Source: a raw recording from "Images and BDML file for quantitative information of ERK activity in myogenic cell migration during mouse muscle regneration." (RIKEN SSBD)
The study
Hindlimb muscle of live mice was injured with cardiotoxin and filmed by two-photon microscopy. At 3 days after injury, mice were imaged before and after injection of DMSO, a MEK inhibitor or a CDK inhibitor, to study myogenic cell migration.

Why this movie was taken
It is one of many recordings, an untreated baseline (inferred from file names) of an R26R-EKAREV/Pax7-CreERT2 mouse later given the CDK1/2 inhibitor roscovitine. No injection occurs within it. Green: nuclei of Pax7-lineage myogenic cells (satellite cells and progeny) carrying EKAREV-NLS; CFP and FRET are summed, so brightness does not report ERK activity. Magenta: tdKeima in non-recombined cells, mainly myofibres. Colours are inferred from filters and may include autofluorescence and bleed-through. Six frames at 0, 5, 11, 16, 21 and 26 min; 0.795 µm per pixel, field about 500 × 490 µm. Each frame projects an 80 µm stack (green maximum, magenta mean). Files join at frame 3, where focus and brightness can step. Sideways drift was corrected; depth drift and tissue deformation remain, so nuclei can fade, appear or shift together.

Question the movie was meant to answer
Before any drug, do the nuclei of myogenic cells in injured muscle change position or shape over about 26 min, and if so, how?

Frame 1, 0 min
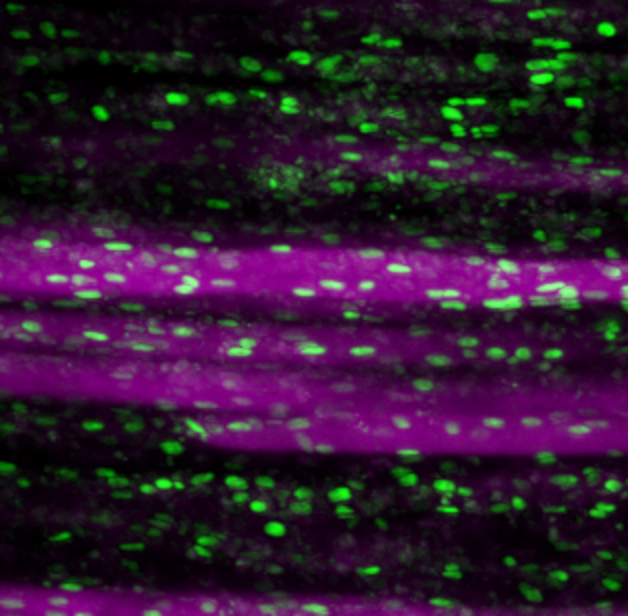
This is living hindlimb muscle three days after cardiotoxin, when satellite cells, the muscle's resident stem cells, are rebuilding lost fibres. Satellite cells normally lie quiescent between a myofibre and its basal lamina. From other work, injury makes them divide, migrate and later fuse, while basal-lamina sleeves left by dead fibres guide their movement along the fibre axis. ERK and CDK activity are the candidate controls that the wider study tests with inhibitors; this recording asks how much nuclei move or change shape before any drug.

The Pax7 lineage has already expanded here: far more EKAREV-NLS nuclei are present than the sparse satellite cells of resting muscle would give. Several tdKeima-rich myofibres persist, separated by lanes with little tdKeima but many labelled nuclei, probably sites of fibre loss now occupied by myogenic cells. One fibre ends bluntly, perhaps a damaged stump or a fibre leaving the imaged depth. Most nuclei are elongated parallel to the fibres, consistent with confinement by that scaffold, while some in the lanes are plumper. Nuclei overlying myofibres may lie above or below them, because depth is projected. Close pairs could be recent daughters or chance neighbours, and one frame cannot show which cells are migrating.

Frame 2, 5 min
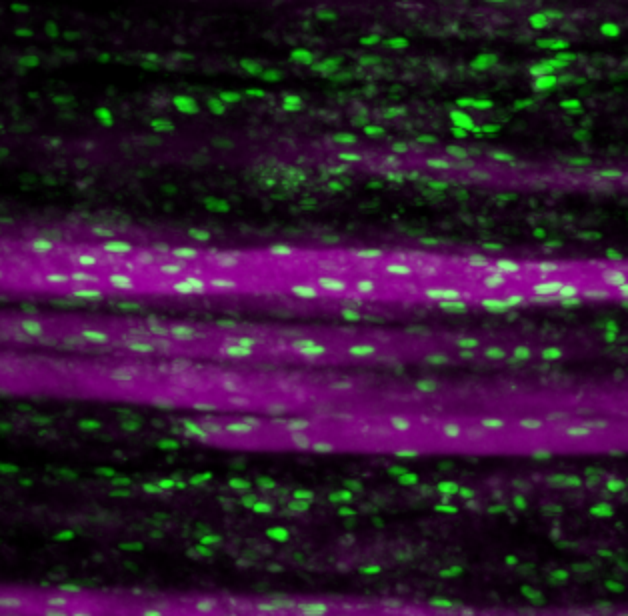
The myogenic cells mostly hold their places over these five minutes, with little reshaping of their nuclei. Nuclei over the tdKeima-rich fibres keep nearly the same spacing, as expected if many are anchored against a fibre or its basal lamina.

The lane above the large intact fibre is less still. Many of its nuclei shift together by a few micrometres, which points to soft tissue deforming rather than cells crawling. A plump, oblique nucleus in the crowded cluster there moves toward the nuclei below it and looks larger, but another plump nucleus far along the same row enlarges, tilts and shifts in the same direction. Tissue moving while the stack was scanned explains both better than one migrating cell.

In the same lane, two elongated nuclei lying in line approach each other, their gap falling from about 44 to 38 µm; this could be the start of crawling. Further along, two touching nuclei come apart. Both lobes were already present at 0 min, so overlapping cells separating in projection is more likely than division.

From other work, myogenic cells in injured mouse muscle average about 28 µm per hour (PMC12917047), so real migration would yield only 2–3 µm here. Continued motion relative to neighbours would support it.

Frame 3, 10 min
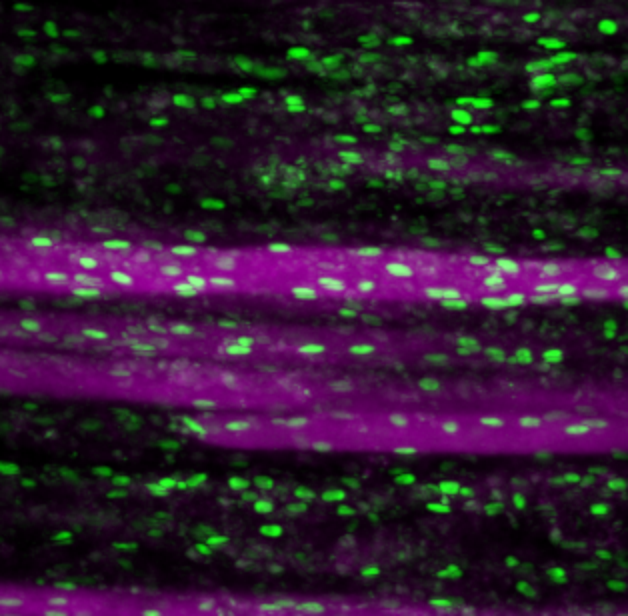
Individual myogenic cells now seem to be moving along the fibre axis, in both fibre-poor lanes and in both directions. Below the blunt-ended fibre, a plump nucleus shifts about 5–6 µm one way and flattens, while an elongated nucleus nearby slides about 6 µm the other way, away from its companion. In the lane above the large intact fibre, the two nuclei facing each other step about 6–8 µm closer each, leaving about 23 µm between them. Several surrounding nuclei barely move, and steps across the axis stay small, so uniform tissue drift cannot explain these opposed steps. Probably these cells are crawling along matrix left by lost fibres, although local deformation or depth change remains possible.

Most nuclei on the tdKeima-rich fibres hold position, including the slender nucleus at the blunt end, supporting anchorage there. One exception is a touching pair on the large fibre, which begins to part by about 4 µm. A few nuclei fade, most likely through a change in depth, since two recordings join in this interval, rather than through cell loss or fusion.

In the upper lane, the enlarged oblique nucleus has shrunk again and parts of its row shift back, as expected from passive tissue motion.

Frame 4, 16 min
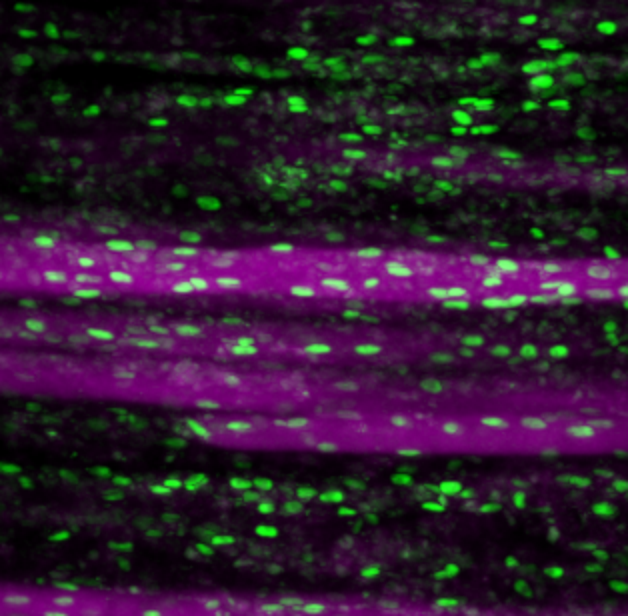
Myofibres and the myogenic cells lying on them are shifting as units, while some cells seem to move independently. In the fibre just below the large intact one, nearly all nuclei slide about 4–5 µm the same way along the axis with their spacing kept. Most nuclei on the large fibre barely move, but a few slide in the same direction by 3–6 µm, so the motion may belong to a tissue layer at one depth rather than to one fibre alone. Layers are probably slipping or deforming relative to each other in loosened, injured tissue. Some nuclei that looked doubled in the sliding fibre now look single, more likely because motion during the stack ended than through fusion.

Against that background, the two nuclei I flagged in the fibre-poor lower lane keep going: the elongated one slides about 4–5 µm further from its companion, and the plump one about 4 µm toward it. Two flatter nuclei further along this lane also continue about 4 µm in the plump one's direction, while many neighbours move 2 µm or less. Repeated steps in fixed but opposite directions strengthen the case for slow crawling, at a pace near tens of micrometres per hour. The facing pair in the upper lane pauses. Nuclear shapes otherwise change little, and no clear mitotic figure appears.

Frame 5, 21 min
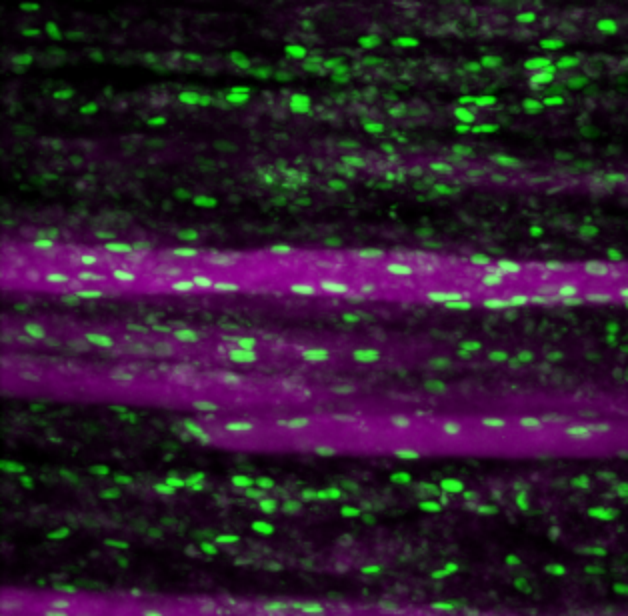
The tissue shifts again, but this time the fibre just below the large intact one moves differently. Its nuclei travel together about 4–5 µm across the fibre axis, while most nuclei on the large fibre move much less. Several bright ones look split into matching parallel stripes, which are most likely motion artefacts, not divisions. Shared motion with near-constant spacing suggests these cells are being carried by their fibre or tissue layer, probably by breathing, muscle tone or slackening in damaged tissue.

In the fibre-poor lower lane, the plump nucleus continues about 3 µm along the axis toward the elongated one, with a similar shift across it, and the elongated one advances about 4 µm, narrowing their gap from about 36 to 30 µm. Many neighbours move about 2 µm or less, so crawling remains the best explanation. The elongated nucleus no longer pulls away from its companion, however, because that one now shifts the same way by a similar amount. It may be following, or a small patch of matrix may be moving both.

The facing pair in the upper lane closes again, to about 17 µm, and the parting pair on the large fibre reaches about 15 µm, almost wholly through one nucleus. Nuclear shapes are otherwise largely maintained, with no clear mitotic figure.

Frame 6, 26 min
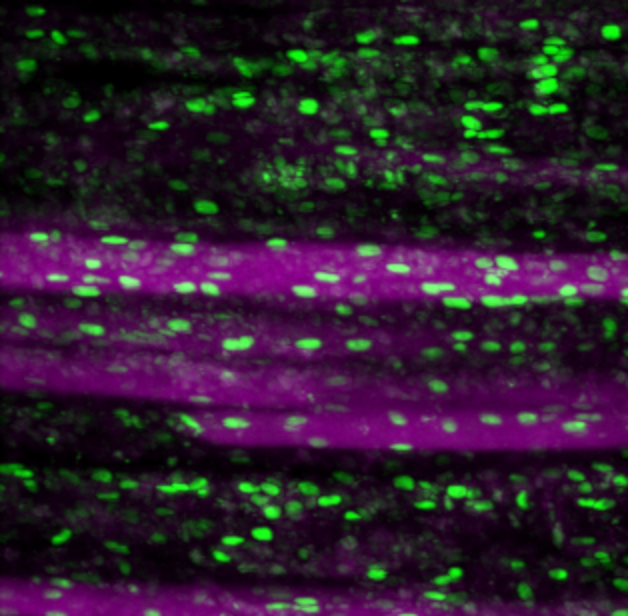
The muscle moves more strongly now, and cells are carried in layers. Nuclei of the fibre below the large intact one move together about 9–11 µm, mostly across the axis, with spacing nearly kept. On the large fibre and in the upper lane, intermingled nuclei shift in opposite senses along one common oblique direction, probably because tissue layers at different depths slide past each other or were scanned at different moments of one motion. Projected neighbours are therefore weaker references for crawling in this interval. Striped nuclei are single again, supporting a motion artefact.

In the fibre-poor lower lane, many nuclei share a shift of about 4–6 µm. The plump nucleus does not follow that shift along the axis and so closes on the elongated one by a further 4–5 µm, while the elongated one moves little beyond it. The companion moves about 11 µm, some 7 µm more than the shared shift, and gains on the elongated one along the axis.

Over 26 min, passive motion is large but comes and goes, whereas a minority of cells, mostly in the fibre-poor lanes, build up displacement along the fibre axis in both directions. That pattern keeps crawling the best explanation for them, without proving it. Nuclear shapes largely persist, with no clear division.

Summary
Three days after cardiotoxin, the Pax7 lineage has expanded into a dense population of EKAREV-NLS nuclei, lying on surviving tdKeima-rich myofibres and filling fibre-poor lanes between them. From other work, these cells migrate in both directions along matrix left by dead fibres (PMC11106391) before fusing to rebuild muscle. From 0 to 5 min most cells hold position. From 10 min a minority move along the fibre axis, in both directions and mainly in the fibre-poor lanes. In the lower lane two nuclei approach each other; their separation falls from about 56 µm at 0 min to 36 at 16 min and 24 at 26 min. In the upper lane another facing pair closes from about 44 to 16 µm. Meanwhile the tissue itself moves. The fibre below the large intact one carries its nuclei along the axis at 16 min, then across it at 21 and 26 min, with spacing nearly kept. Passive displacement therefore affects many cells but does not build up steadily, while probable crawling is confined to a minority. Nuclei largely keep their elongated shapes, and no clear mitosis or fusion appears; dividing cells could be missed, because an NLS reporter disperses when the nuclear envelope opens.

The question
The movie answers this partly. Nuclei do change position, in two ways. Groups shift together as fibres and tissue layers move, shown by comparing 16, 21 and 26 min. Others move persistently along the fibre axis: by 21 min about one tracked nucleus in ten has gone more than 8 µm along it, relative to its region, and almost none that far across it. In the lower lane, between 0 and 26 min, one nucleus advances about 20 µm and the other about 10 µm the opposite way. Such paces, roughly 20–45 µm per hour, fit crawling; an independent study measured a mean of 28.5 µm per hour in another injured mouse muscle (PMC12917047). Shape changes little. The plump lower-lane nucleus thins from about 10 to 8 µm while it advances and is plump again at 26 min, which could reflect squeezing but also depth change; other brief plumping, doubling or fading fits depth change, overlap or scan-time motion. Projection, sparse sampling, the join between 5 and 10 min and the strong layer motion at 26 min prevent a reliable migrating fraction or speed distribution.

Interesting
First, two touching nuclei on the large intact fibre separate along it, from about 6–7 µm to 19 µm, one staying nearly fixed; most of this builds up gradually from 10 min. It could be a cell crawling on a surviving fibre, or daughters parting; confident of the separation, unsure of cause. Depth-resolved tracking with a membrane label, plus EdU, would test it.

Second, a row in the lower lane closes up: its end nuclei go from roughly 45 to 27 µm apart, becoming almost end-to-end by 26 min, while a small nucleus between them appears to slip past one end. This might be alignment before fusion, but cells crawling past each other at different depths fit as well; low to moderate confidence. Longer imaging with membrane labelling, then myogenin and myosin staining, would test it.

Third, a granular cluster tens of micrometres wide persists beside the thin upper fibre, unlike discrete nuclei. It may be autofluorescent fibre debris or debris-laden macrophages; confident it persists, unsure of identity. Spectral imaging, reporter-negative controls and F4/80 staining would distinguish these.

